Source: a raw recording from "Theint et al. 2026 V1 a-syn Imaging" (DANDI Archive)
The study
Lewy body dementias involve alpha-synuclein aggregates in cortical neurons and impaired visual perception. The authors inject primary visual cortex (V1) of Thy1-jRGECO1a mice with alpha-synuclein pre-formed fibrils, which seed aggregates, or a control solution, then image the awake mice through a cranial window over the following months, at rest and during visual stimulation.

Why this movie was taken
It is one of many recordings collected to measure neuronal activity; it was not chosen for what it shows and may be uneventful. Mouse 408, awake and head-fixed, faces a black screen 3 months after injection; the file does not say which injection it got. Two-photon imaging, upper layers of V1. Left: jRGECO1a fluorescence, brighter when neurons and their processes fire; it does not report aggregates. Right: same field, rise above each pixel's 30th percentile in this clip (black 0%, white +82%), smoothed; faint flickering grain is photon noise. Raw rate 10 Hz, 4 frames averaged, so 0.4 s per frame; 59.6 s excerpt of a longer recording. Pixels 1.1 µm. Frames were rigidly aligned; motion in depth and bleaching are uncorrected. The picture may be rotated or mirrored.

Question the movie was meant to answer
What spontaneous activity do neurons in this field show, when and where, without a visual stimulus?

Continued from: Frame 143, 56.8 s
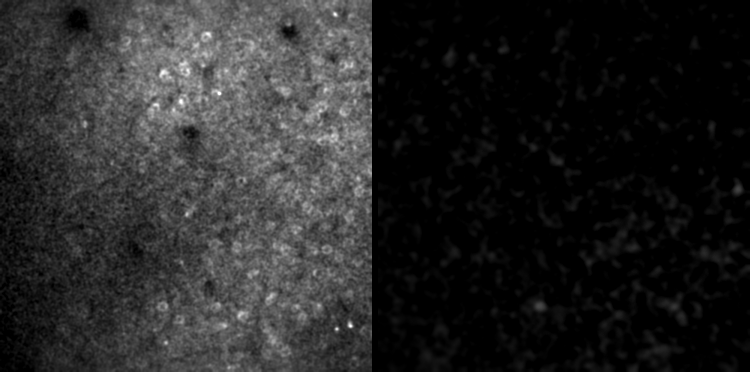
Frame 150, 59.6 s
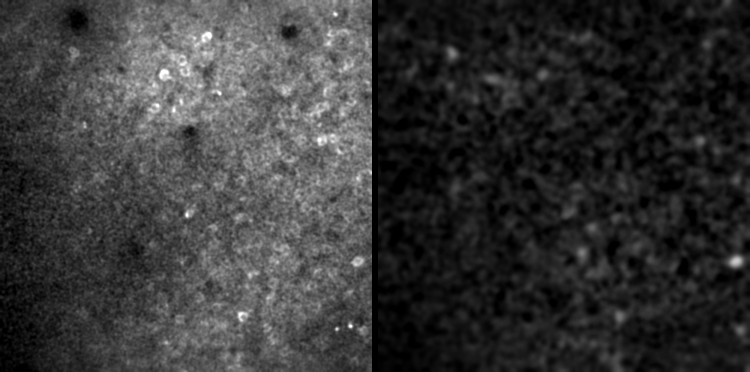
V1 falls into a still deeper lull, then returns with one strong burst and a longer run of firing that passes between neurons. Almost nothing is above baseline at 57.2 and 57.6 s, with neuropil about 6% below baseline at first, though many rings remain visible, so the quiet is real rather than lost focus. At 58.0 s two somata rise while neuropil is still at baseline. One of them, a lower-field neuron previously seen as a resting ring, is filled and far stronger than any other cell by 58.4 s. It stays strong at 58.8 s and is weak by 59.2 s, which fits a burst lasting about a second, followed by calcium clearance.

Neuropil stays lifted by about 7 to 9% from 58.4 to 59.6 s, suggesting sustained synaptic drive, perhaps with arousal, while the active cells change. An adjacent cell-rich-side pair peaks at 58.8 s, one member already raised at 58.4 s. A dim-side soma appears at 59.2 s, and a border neuron is strongest at 59.6 s. The dim-side soma shows no clear ring at rest, as expected where resting signal is low, so its identity as a single cell is less certain.

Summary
Upper-layer V1 neurons fire when recurrent, thalamic and arousal-related inputs push them past threshold. Calcium then enters and brightens jRGECO1a, while the neuropil glow reports activity pooled across many dendrites and axons. The excerpt opens with its largest field-wide event: neuropil reached about 26% above baseline at 0.4 s, then fell to about 9% below it by 1.6 s. After that, with only a black screen in view, the network stayed sparse. Typically about three somata stood clearly above their surroundings in a frame, and their membership changed within about a second. Strong single-cell rises stood out at 4.4, 14.0, 21.2, 29.6, 31.6, 46.8, 50.0, 52.4 and 58.4 s, probably from bursts of spikes. Because the signal can halve in 110 to 180 ms in mice of this kind (PMC6181368), rises that lasted a second or more probably reflect continued spiking. Broader events, with many cells or the neuropil rising together, came at 0.4, 18.0, 21.2 to 22.8, 33.2, 36.4, 40.4 to 40.8, 46.4, 53.2 and 56.4 s, probably under shared input or arousal. Lulls came at 1.6, 24.8, 30.0 to 31.2, 48.0, 54.0 and 56.8 to 57.6 s. The somata and vessels in view stayed the same between active and quiet moments, so depth shifts do not explain these swings. After the opening event, no lasting trend in activity was evident.

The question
The movie answers it largely for when and where, not for why. Scattered somata fire spontaneously, mostly on the cell-rich side, less often in the smaller bright cluster, and rarely on the dim side, where low signal could hide firing. Of about 150 soma-sized sites that rose clearly, about half did so once and about a quarter in three or more episodes. Firing was not independent: the number of active cells varied from frame to frame about twice as much as when each cell's record was shifted at random in time, with up to 13 active together at 21.2 s, and it rose and fell with neuropil (correlation about 0.57). So sparse firing rides on brief, usually subsecond swings of shared drive, though single cells also burst when neuropil is low (14.0, 37.6 and 52.4 s). Firing rates, exact onsets and triggers remain unknown, since nothing here reports movement or pupil size. With the injection unknown, nothing can be attributed to alpha-synuclein.

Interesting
1. Some neurons fired repeatedly while most were raised only briefly. One on the cell-rich side burst at 4.4, 12.8, 17.2, 34.0, 49.6 and 52.4 s, another at 4.4, 7.6, 40.0 and 46.8 s, and an edge cell at 14.0, 16.4 and 21.2 s. They may be more excitable or better connected. Confidence is high for repetition, low for cause. Track the same cells over longer recordings, then patch them.

2. An adjacent pair and a nearby soma rose together at 38.4 and again at 40.8 s, with neuropil. Random time shifts rarely reproduce this, but the trio was picked because it looked coordinated. It could be a small recurrent ensemble or three cells sharing a field-wide input. Confidence is low. Test for recurrence in a longer, faster recording with pupil and locomotion tracking.

3. Tiny bright puncta in the lower field persist from 0.0 to 59.6 s and never stand out above baseline. They could be lysosomal sensor deposits, which are bright and respond less to activity than the surrounding soma (PMC4846379) and also occur in Thy1-jRGECO1a mice (PMC6181368), or autofluorescent lipofuscin; they are not evidence of aggregates. Confidence in their steadiness is high, in their identity low. Test with z-stacks, spectral imaging and lysosome staining.

